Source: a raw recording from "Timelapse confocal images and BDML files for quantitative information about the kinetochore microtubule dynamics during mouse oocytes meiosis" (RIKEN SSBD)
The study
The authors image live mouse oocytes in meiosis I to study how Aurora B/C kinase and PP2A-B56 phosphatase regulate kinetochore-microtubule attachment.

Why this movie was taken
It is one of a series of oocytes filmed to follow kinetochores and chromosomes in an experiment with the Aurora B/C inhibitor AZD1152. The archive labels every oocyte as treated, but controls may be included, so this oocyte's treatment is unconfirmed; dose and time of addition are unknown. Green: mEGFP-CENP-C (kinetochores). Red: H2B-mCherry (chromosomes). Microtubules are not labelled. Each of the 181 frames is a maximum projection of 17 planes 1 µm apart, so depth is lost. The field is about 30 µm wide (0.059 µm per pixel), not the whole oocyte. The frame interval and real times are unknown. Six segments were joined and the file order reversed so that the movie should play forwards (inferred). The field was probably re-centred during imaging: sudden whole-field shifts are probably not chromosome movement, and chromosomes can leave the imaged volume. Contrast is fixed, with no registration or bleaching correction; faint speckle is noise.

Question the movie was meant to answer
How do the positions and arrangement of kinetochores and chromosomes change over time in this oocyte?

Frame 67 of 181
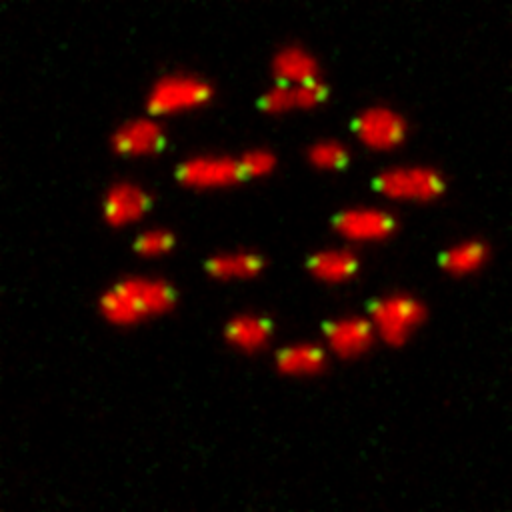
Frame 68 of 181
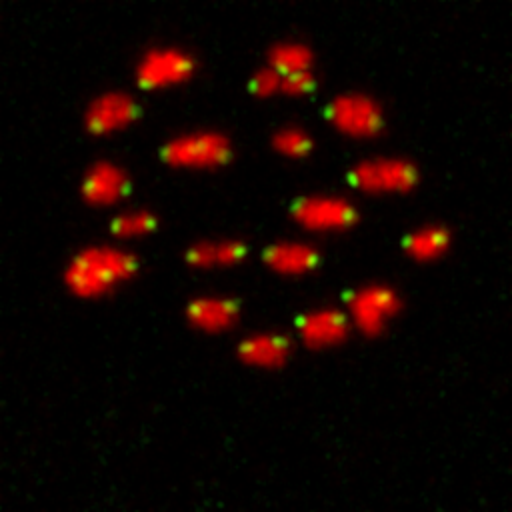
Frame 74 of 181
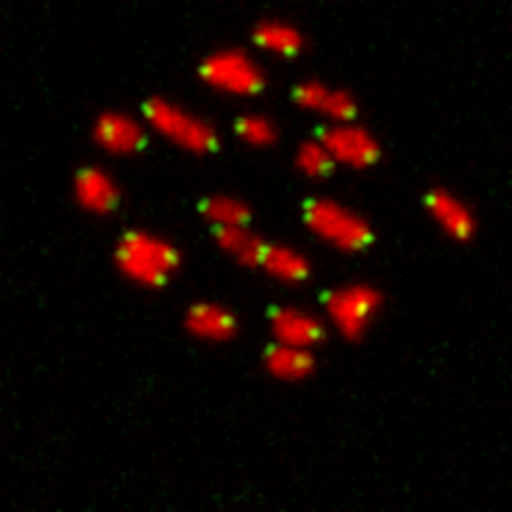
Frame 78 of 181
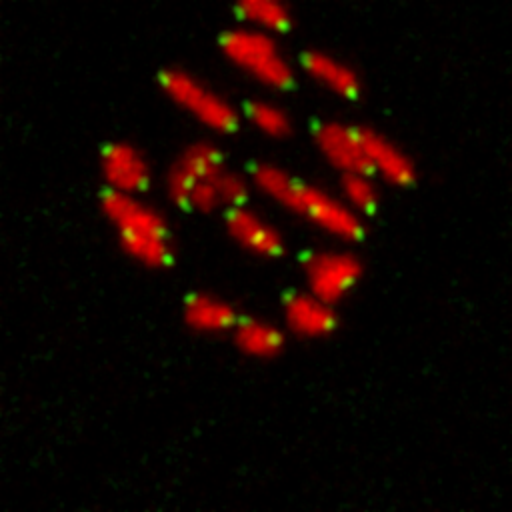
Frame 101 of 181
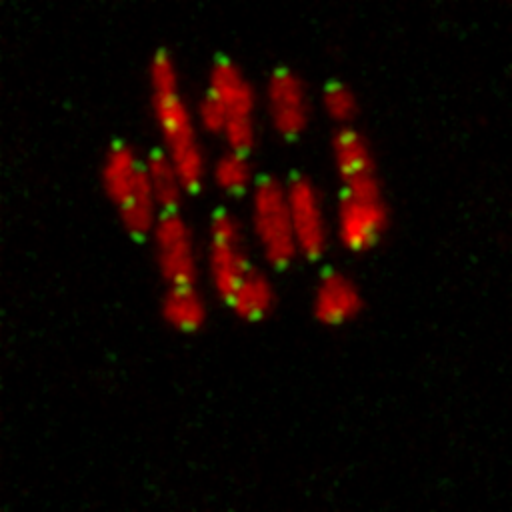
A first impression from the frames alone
Parted homologues repeatedly separate and return, as if breathing along the spindle axis. Seen: the kinetochore spacing measured in the notes goes from about 5.7 to nearly 9 µm (frame 69), back to 5.5 (74), out to 9.3 (78), and later about 9 (93) and 6 (101), with no chromatin visible between the bodies while they face opposite poles and stay close to the axis. Established: free univalents in mouse oocytes often move independently or biorient their sisters. Inference: repeated return could mean an elastic thread undetected by H2B, or balanced poleward pull and arm ejection acting on two unlinked univalents. The movement of one partner relative to the other could tell these apart. Identity after frame 93 is less sure.

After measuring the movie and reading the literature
One chromosome pair parts, partly closes, parts again
In one of four filmed mouse egg cells, the two halves of a small chromosome pair pulled clearly apart along the division axis, came about half-way back together and moved apart again, and the movie cannot show whether a hidden thread still joined them.

In meiosis I the two homologues of a pair should stay joined while pulled towards opposite poles. In one of four oocytes, one small pair visibly comes apart. Its halves touch at frames 59-63, then part along the bivalent axis: spacing rises from 2.2 µm (frame 63) to 9.6 (70), falls to 4.7 (75), rises to 9.3 (78) and stays near 7.7 to frame 82. After that the right partner is lost among overlapping chromosomes, so the excursion claimed for frames 93-101 is not confirmed. What stands is one and a half cycles.

Projection cannot explain it all. Three other traced pairs also shortened at 74-75, but a large neighbour kept 0.99 of its length while this pair fell to 0.59. True 3D distances remain unknown.

The first reader's main question, whether the halves are still joined, is not answered, and most tests do not favour a link. Kinetochores of five of five joined pairs step together (0.64-0.96). The parted halves do not (-0.04 to 0.33, depending on the reference), and fall within the wide range of unrelated kinetochores. The thin link of a second pair is plainly visible in H2B; this gap is black. Opposed, spring-like movement is not established. The first opening was mostly one partner, the reopening mostly the other. For a link: the halves start in contact, return together at 70-75, and hold their sideways alignment during the first parting as tightly as joined pairs; later (67-82) this no longer differs from unrelated chromosomes. I put a weak, over-stretched bivalent at 50% and two free univalents at 40%. Microtubules are unlabelled, so pole attachment and pulling are inferred.

None of three other oocytes shows a comparable parting and return. One shows a small pair widening to 3.7 µm with a near-dark gap in a single frame, which is not a repeat. My search was sampled and insensitive, and drug status is unknown.

The record has no paper text and the owning paper was not found. The nearest paper opened, PMC4507009, already reports aligned homologues in aged mouse oocytes with no H2B between them, allows for a hidden link, and describes later independent oscillation. Separation and rejoining is known for thread-linked fly homologues (PMC2615114). Left as new is one pair closing half-way and reopening below the published stretching threshold: a new case of a known kind. Needed: original z-stacks, frame times, mouse age and treatment.

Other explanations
1) Two unlinked univalents, each held towards an opposite pole and moving separately (about 40%, raised from 30%). For: step coupling like that of unrelated kinetochores and below 5 of 5 joined pairs; first opening mostly A (5.8 of 7.4 µm), reopening mostly B (3.1 of 4.5 µm). Against: both partners move inward from 70 to 75; close lateral alignment at 62-71; no published univalent signature (over 10 µm within 15 min), though frame time here is unknown.
2) A true elastic thread that recoils (about 15%, inside the leading explanation). Predicts opposed moves. Moves over 2-4 frames give r -0.22 to -0.05 with a mean centre, but +0.11 to +0.30 with a median centre; the circular-shift null is -0.59 to 0.74. No support, not excluded.
3) Tilt, set rotation or spindle-length change alone (about 5%). Contributes, since T, L and Q also shorten; not the whole, because C1 kept 0.99 while the pair fell to 0.59. True 3D distance cannot be known from the projection.
4) Identity swap (about 5% for 59-82; high after 82). Weakest links are 67-68 and 75-76, where one body overlaps a larger bivalent.

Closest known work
PMC4507009 (opened; Sakakibara et al. 2015, RIKEN). Same: live mouse oocyte, 2mEGFP-CENP-C and H2B-mCherry; a bivalent stretches until no H2B is seen between homologues, axis stays aligned (up to 233 min), authors say a functional link is possible; later the kinetochores oscillate independently as univalents. Differs: aged or Sycp3-null mice, 3D tracking, hyperstretching defined as over 12 µm and reported on entry into metaphase I. What is left as new: one pair, at most 9.6 µm in projection, apparently earlier, closing half-way and reopening; mouse age unknown. The passages read do not describe such partial closing before the independent phase.
PMC2615114 (opened in passages; Hughes et al. 2009). Same: homologues on opposite half-spindles separate and rejoin in prometaphase I. Differs: Drosophila achiasmate chromosomes with visible heterochromatin threads, and true rejoining.
PMC4755749 (not opened; abstract): precocious bivalent disintegration in human oocytes.
PMC3898714 (not opened; abstract): checkpoint and cohesin-determined kinetochores in mouse oocytes.
PMC4207608 (not opened; abstract): topoisomerase II and heterochromatin separation in flies.

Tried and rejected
Opposed movement as proof of a spring: sign depends on the set centre, null is broad. First-pass correlations in a check discarded: wrong spots for two controls at frames 67 and 70 (13 µm lengths), corrected in a check. My earlier range for unrelated kinetochores (-0.34 to 0.29, eight combinations) was too narrow; with 26 it is -0.60 to 0.70. Alignment as proof of a link: fails at 67-82. Linking the pair to two single chromosomes at opposite poles at 154-155, just before general anaphase at 156: identity cannot be carried there from 82. Tracking past 82: ambiguous. Red-gap values at 75-76 not used (another bivalent overlaps). Not possible here: 3D distance, laser cut, DNA dye, frame time.

